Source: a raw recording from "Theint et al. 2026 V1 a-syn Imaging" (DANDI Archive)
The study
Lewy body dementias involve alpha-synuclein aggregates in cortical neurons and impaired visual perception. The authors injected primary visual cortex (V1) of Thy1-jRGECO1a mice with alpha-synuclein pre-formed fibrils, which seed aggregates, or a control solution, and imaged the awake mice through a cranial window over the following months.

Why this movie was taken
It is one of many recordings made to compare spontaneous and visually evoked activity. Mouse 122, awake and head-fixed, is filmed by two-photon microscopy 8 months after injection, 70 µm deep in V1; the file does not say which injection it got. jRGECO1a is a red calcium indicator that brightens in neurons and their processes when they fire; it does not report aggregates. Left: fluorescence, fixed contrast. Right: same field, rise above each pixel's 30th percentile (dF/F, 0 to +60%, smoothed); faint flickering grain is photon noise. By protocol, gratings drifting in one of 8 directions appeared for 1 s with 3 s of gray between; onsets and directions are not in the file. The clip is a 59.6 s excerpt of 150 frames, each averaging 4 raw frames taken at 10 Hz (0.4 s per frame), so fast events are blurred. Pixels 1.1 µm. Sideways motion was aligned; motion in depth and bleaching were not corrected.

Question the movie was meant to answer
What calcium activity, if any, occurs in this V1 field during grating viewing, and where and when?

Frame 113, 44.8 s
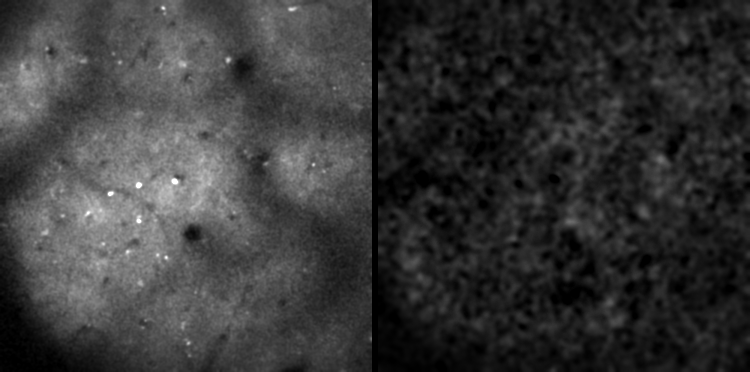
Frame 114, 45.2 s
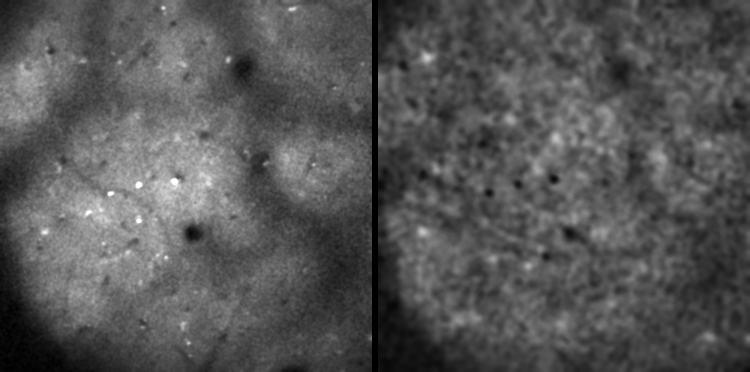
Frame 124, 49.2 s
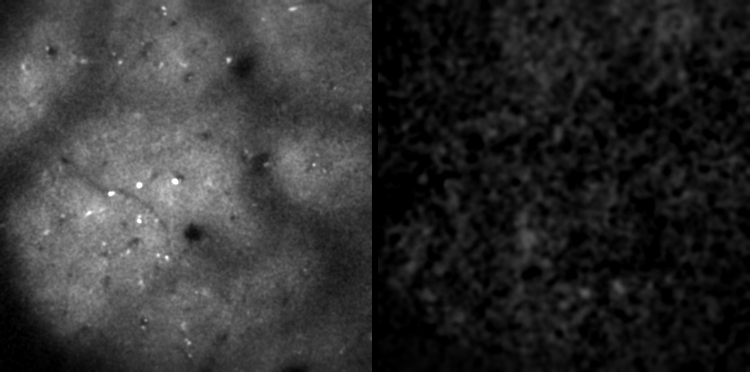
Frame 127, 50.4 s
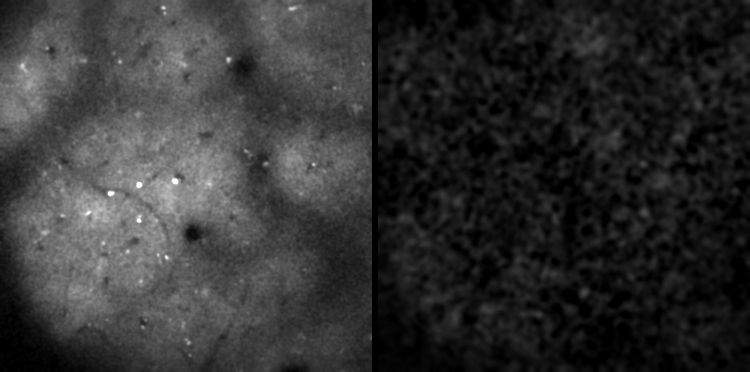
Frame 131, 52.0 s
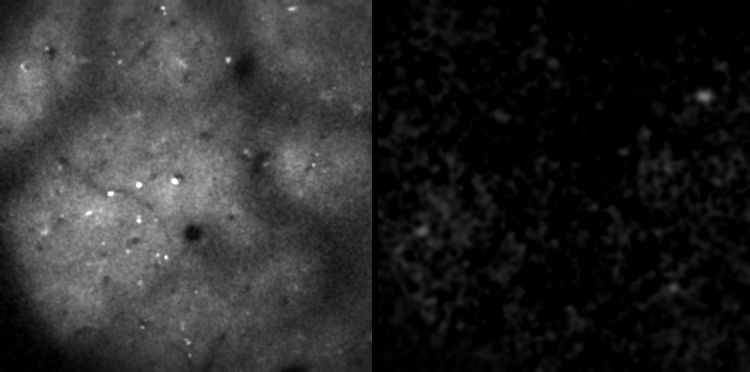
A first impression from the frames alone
A superficial neuron goes from silence to seconds-long activity late in the clip. Seen: in the kymograph this site is flat for about 35 s, flares near 36.4 s and more weakly at 41.2 s, then stays bright from 51.2 s to nearly the end with one short gap near 54.5 s, including while the neuropil falls to baseline (52.0-52.4 s). Known: jRGECO1a signal from a brief burst decays within about a second, and gratings last 1 s, so a plateau of several seconds needs sustained or repeated firing. Inference: this could be an arousal-linked state change, a layer 1 or upper layer 2 cell with persistent firing, or early hyperexcitability. Injection status is unknown, and a slow focal drift could exaggerate the change.

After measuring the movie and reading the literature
One neuron fires late as the brain shifts
A nearly silent cell near the surface of a mouse's visual cortex lit up in bursts for several seconds late in a one-minute film; the firing looks real and ordinary, but the tissue also shifted and jiggled more in that half, so how sudden the change was and what caused it are unsettled.

What could not be tested comes first. There is no running or pupil record, no grating onsets, no depth stack, no injection identity, and the source paper could not be opened. The cause of this event is therefore inferred.

The event itself is seen. A ring about 10 pixels wide with a dark centre appears in the fluorescence panel above the right-hand tissue patch. Its surround-subtracted signal averages 0.9% in the first 30 s, reaches 43% at 36.4 s, flickers near 41 s, falls back, then jumps from 5% to 40% within one frame at 51.2 s. It stays mostly at 20-47% to the end, apart from a dip to 6% at 54.8 s. Five upward crossings of 20% all come after 36 s. A weak ring is already visible at 8.8 s, so it was not wholly silent. Averaging four raw frames may have fused separate transients into a plateau; it cannot make a ring come and go. 'Late' refers only to this excerpt.

In Thy1 lines jRGECO1a halves in 110-180 ms, so seconds of brightness imply repeated spiking.

Focus is a genuine confound. Inert structure changes after about 30-36 s, and its score correlates with the cell, by 0.42-0.55 even from frame 81. It also rises around the 51.2 s onset. But focus does not drive the switching: at high local score, 0 of 9 frames before frame 129 show the cell above 20%, against 14 of 17 afterwards; all 5 low-score late frames still do; and frame-to-frame changes are uncorrelated (r -0.15). Refocusing may still have hidden earlier activity.

Is it arousal? Median jitter triples in the second half, and of 13 active sites 5 rise and 5 fall, which fits known V1 cells that switch on or off with arousal. But jitter peaks during the gap, when the cell dims, is high in frames 113-118, when it is off, and is low in the 51-54 s bout; the detrended late correlation is about 0.23. I therefore put a state link at only 45%.

The global signal follows a 4 s rhythm matching the grating protocol, but the cell's five crossings do not share a phase. That is too few to exclude direction tuning.

The pattern is common. Four of five other movies have a site quiet in the first half and active for at least 3.2 s in the second; four of five have the reverse. Nothing supports early hyperexcitability. The nearest opened paper is PMC9279161; one unlabelled example is all that is added. The first reader's observation stands, its focus caveat is partly justified, and its arousal reading is possible but weak.

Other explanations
1. Pure depth shift or refocusing (about 10%). For: structural step from about 30-36 s, coincident with the first flare; slow correlation with the cell. Against: 0 of 9 versus 14 of 17 at high local proxy, and no frame-to-frame coupling. A micrometre shift confined to this cell cannot be excluded.
2. Grating response, perhaps with a preferred direction (about 20% as main driver). For: the global signal has a 4.0 s period in 0-30 s and about 3.9 s in 30-60 s, matching the protocol. Against: the five crossings fall at 0.4, 0.4, 1.2, 3.2, 3.6 s of the 4 s cycle, phase averaging is nearly flat, and bouts outlast one 1 s grating. Five crossings are too few to exclude tuning; directions are not in the file.
3. Ordinary sparse or spontaneous firing with no state change (about 25%). For: comparable sites in 4 of 5 other movies. Against: nothing direct.
4. Fibril-induced hyperexcitability (about 4%). For: hyperactivity in other fibril models (PMC8643497 passages, PMC11733020 abstract). Against: injection unknown, one cell, similar sites in other mice, source title reports hypoactivity.
5. Intrinsic persistent firing or a layer 1 interneuron class: untestable, no cell-type label.
6. Neuropil, saturation or display scaling: rejected.

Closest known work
PMC9279161 (opened), nearest: mouse V1 layers 1-3, two-photon; some excitatory cells are active in arousal, others in inactivity, and interneuron subtypes differ likewise. Same: superficial V1 cells turning on and others off within a recording. Differs: state measured and cells identified there. Left as new: only this single unlabelled example.
PMC5030095 (opened): 47% of V1 excitatory neurons locomotion-responsive during gratings. Differs: running measured.
PMC11289260 (opened): V1 responses more sustained during locomotion. Differs: within-stimulus dynamics.
PMC6181368 (opened) and PMC4846379 (opened): jRGECO1a half-decay in V1 110-180 ms in Thy1 lines, 390 ms with AAV, so seconds of signal imply repeated spiking; lysosomal puncta may explain static bright dots.
PMC7318612 (opened): z-motion during behaviour can mimic activity. Differs: vessel dye, boutons.
PMC8643497 (passages opened): S1 after striatal fibrils, increased whisking-associated activity. Differs: region, injection, population result.
PMC11733020 (abstract only): motor cortex hyperexcitability with aggregates.
PMC12324519: source, not openable.

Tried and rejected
Tests that could not be run: running and pupil comparison, grating onsets and directions, a depth stack or calcium-insensitive label, the raw 10 Hz frames outside the excerpt, injection identity, the source text.
Tests that came out against or weak for the state reading: jitter peaks in the gap and in an off period; detrended late correlation about 0.23. The circular-shift p of 0 for jitter reflects two upward trends and is not used.
- Lateral misalignment: residual shifts within about 0.3 px against a 10 px ring.
- Puncta as controls are noisy: late/early ratios have median 0.96 and 10th-90th percentile 0.80-1.12, no wider than the early null (0.86-1.22), and on/off ratios 0.81-1.17. Punctum (87,334) falls to 0.64 late, likely contaminated by the adjacent bright ring; unresolved.
- The first structural-score trace reused template frames; replaced.
- 50 um movie as a depth reference: field does not look like the same area by eye.

